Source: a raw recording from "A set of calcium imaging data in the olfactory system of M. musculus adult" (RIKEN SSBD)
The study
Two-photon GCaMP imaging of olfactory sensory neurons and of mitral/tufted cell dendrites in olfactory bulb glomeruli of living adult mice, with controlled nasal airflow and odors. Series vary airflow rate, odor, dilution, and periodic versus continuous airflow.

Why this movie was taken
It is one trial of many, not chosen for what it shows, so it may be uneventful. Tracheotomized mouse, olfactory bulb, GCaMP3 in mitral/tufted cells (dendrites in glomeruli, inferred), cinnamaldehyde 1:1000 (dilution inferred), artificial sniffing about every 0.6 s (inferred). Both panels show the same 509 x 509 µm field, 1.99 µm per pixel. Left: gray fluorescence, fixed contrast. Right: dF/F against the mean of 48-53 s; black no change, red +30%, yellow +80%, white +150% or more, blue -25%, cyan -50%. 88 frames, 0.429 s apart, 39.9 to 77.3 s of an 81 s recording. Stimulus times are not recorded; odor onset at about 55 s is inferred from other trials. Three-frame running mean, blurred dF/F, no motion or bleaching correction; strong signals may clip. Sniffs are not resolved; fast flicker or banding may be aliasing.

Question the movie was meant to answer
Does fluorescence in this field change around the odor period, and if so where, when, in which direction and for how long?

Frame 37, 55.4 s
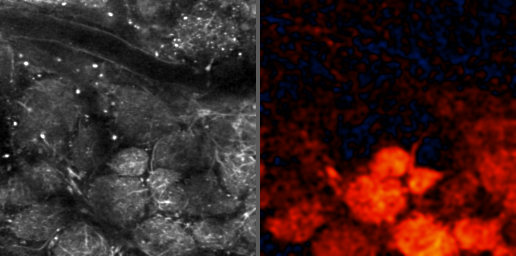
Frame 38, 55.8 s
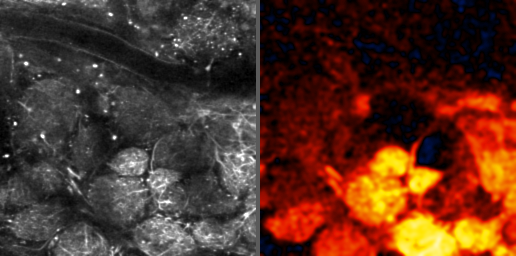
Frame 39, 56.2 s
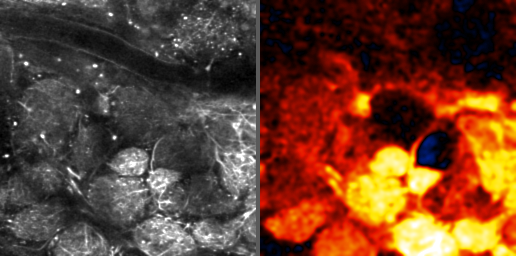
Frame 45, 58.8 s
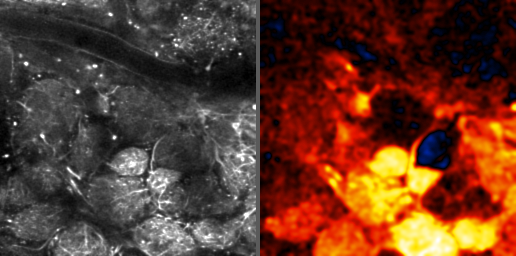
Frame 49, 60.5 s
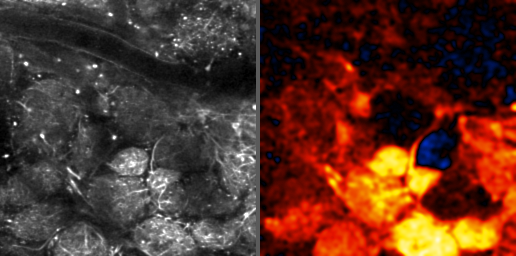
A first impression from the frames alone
One glomerulus is suppressed during odor beside strongly excited neighbours. From 56.2 s the unit sits about 7-10% below its 48-53 s level, with a sharp border against dendrites that rise 60-120%. Scattered light from those neighbours would hide a dip, so the true loss may be larger. Its aliased sniff rhythm roughly halves during odor and returns afterward. Lateral inhibition and loss of tonic airflow-driven input (blocked or shunted receptor axons, or odorant antagonism at the receptor) are both open. The rhythm loss leans toward lost input.

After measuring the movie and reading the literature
Odor quiets one glomerulus among excited neighbours
In one trial, while cinnamaldehyde excited six other sniff-pulsing patches of a mouse's olfactory bulb, one glomerulus out of seven instead became about 5-12% dimmer with its sniff rhythm roughly halved, and both came back within about three seconds after the neighbours' excitation ended; the cause is untested.

One of seven sniff-modulated patches in this field loses fluorescence during cinnamaldehyde; the other six are excited. This is one glomerulus in one trial, and no other movie was available.

The dip itself is secure. In its core it reaches 12.5%, and every odor frame used is below the lowest pre-odor frame. Because that region was drawn from the dip, I repeated the measurement on a region chosen only from the pre-odor rhythm: -5 to -9%. The first reader's 7-10% is fair. The border is sharp on most sides, but the right third of the outline shows almost no net change. Motion, saturation and display scaling do not explain it. The running average can blur timing by a frame but cannot create a dip lasting about 13 s.

The rhythm claim also holds. A 0.6 s sniff sampled every 0.429 s should appear at 0.66 Hz; the unit peaks there, and its phase runs down the rows as a line scan predicts. Amplitude falls from 3.0 to 1.7% and returns to 3.3%. None of the other six patches loses rhythm during odor, which argues against a general fall in airflow. After odor the picture reverses: the unit regains brightness and rhythm, while all six others stay 10-16% below baseline with a weaker rhythm.

The cause is untested. A joint loss of mean and rhythm, with phase moving less than about 20 degrees, looks like reduced sniff-driven input, and I lean that way at about 47%. Inhibition of the output-cell dendrites by neighbours is nearly as likely, about 42%. Two arguments I first used against it proved weak. The dip seems to ignore the neighbours' adaptation, but once 5% or more leaked light is subtracted it follows them (correlation -0.38 to -0.74). And the apparent persistence after neighbours fall is not specific, because all seven patches are below baseline at that moment. Scattered light probably hides part of the loss, perhaps bringing the core to 15-22% for 2-5% leak, but this rests on the leak assumed.

Odor-suppressed mitral/tufted glomeruli are known. In the nearest paper opened, PMC8059884, they are nearly always matched by reduced glutamate; PMC11908152 explains purely suppressed glomeruli by interglomerular inhibition; PMC13116878 describes airflow-driven basal activity that allows decreases. What I did not find in the passages read is the halved sniff rhythm at nearly constant phase. The source paper could not be opened and may contain it. Axon or glutamate imaging in the same glomerulus, and GABA block, would decide.

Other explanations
1. Lateral (interglomerular) inhibition of output-cell dendrites, about 42%. For: onset together with neighbour excitation; with leak of about 5% or more the dip tracks neighbour adaptation; known in the field. Against: the adjacent flat glomerulus (115,138) is not suppressed (+3%), though inhibition can be selective; the rhythm falls together with the mean, which is compatible with either view.
2. Field-wide fall in nasal airflow at the valve switch, about 3%. Against: 6 of 6 other sniff-modulated patches are excited and none loses rhythm in the same frames. A weaker airflow could be masked by odor excitation in those six, so this control is good but not perfect.
3. Motion or focus shift, about 3%. Lateral shift is at most 0.4 um and outlasts the dip. Axial shift was not directly testable.
4. Blood-volume absorption or vessel dilation, about 3%. Against: onset within one to two frames, glomerular shape, rhythm loss.
5. Display, averaging or baseline artefact, about 2%. Against: gamma and offset variants give -10.0 to -13.2%; the right panel agrees, though it comes from the same recording and is not independent evidence.
6. Leaked neighbour light cancelling the rhythm: unlikely. Row-corrected odor phases of the oval, triangle, bottom and lower neighbours are 44-64 degrees and the right one 11, against the unit's pre-odor 56. Against my reading: the unit's odor phase (36) moves toward the right-hand neighbour and away from the others, so the leak is not a simple average.

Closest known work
Nearest opened: PMC8059884, two-color glutamate and calcium imaging of mouse mitral/tufted glomeruli. Same: odor-suppressed glomeruli, 1.8% of glomerulus-odor pairs under anesthesia and 21% awake for calcium, nearly always with reduced glutamate; it lists receptor inhibition, OSN adaptation and loss of external tufted drive as possible causes. Left as new: a dip with the sniff rhythm halved at nearly constant phase, and post-odor return in this glomerulus while 6 of 6 others undershoot. I did not find these in the passages read, which were searched by keyword and not read whole.
PMC11908152 (opened): purely suppressed mitral/tufted glomeruli; suppression grows with excitation, explained by interglomerular inhibition in a model. Supports the rival.
PMC6597857 (opened): artificial inhalation; inhalation-linked suppression in 8 of 93 mitral and 5 of 240 superficial tufted cell-odor pairs. Single cells.
PMC13116878 (opened): glomerulus-specific basal activity partly driven by airflow, said to allow odor-evoked decreases. Awake, slow indicator readout.
PMC7335155 (opened): antagonism in sensory neurons with odor mixtures.
PMC6367436 (opened): strong lateral inhibition from about 5% of surrounding glomeruli on average.
PMC6474342 (Economo 2016): not available.

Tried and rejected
Motion, duplicate frames, saturation, gamma/offset and baseline-noise windows do not produce the dip. The 3-frame mean and excerpting can shift onset or recovery by about one frame but cannot create a 13 s dip; they also weaken the sniff rhythm by a constant factor, so the before/during ratio survives.
Claims of mine weakened on recheck: (1) that the first reader underestimated the depth: the odor-independent ROI gives -5 to -9%; (2) that the dip outlasts neighbour excitation: all 7 patches are below baseline at that time, and after averaging two rhythm cycles the unit starts recovering at about 68-69 s, roughly when neighbours reach baseline; (3) that the dip ignores neighbour adaptation: depends on assumed leak.
Other adverse measurements: a disc at (148,192) reads +5.9% with rhythm 3.2 to 2.4%, and the right third of the outline shows almost no net dip, either because leak from bright dendrites fills it or because only part is suppressed. The first cluster-size control was uninformative owing to dark pixels; the repeat excluded them.

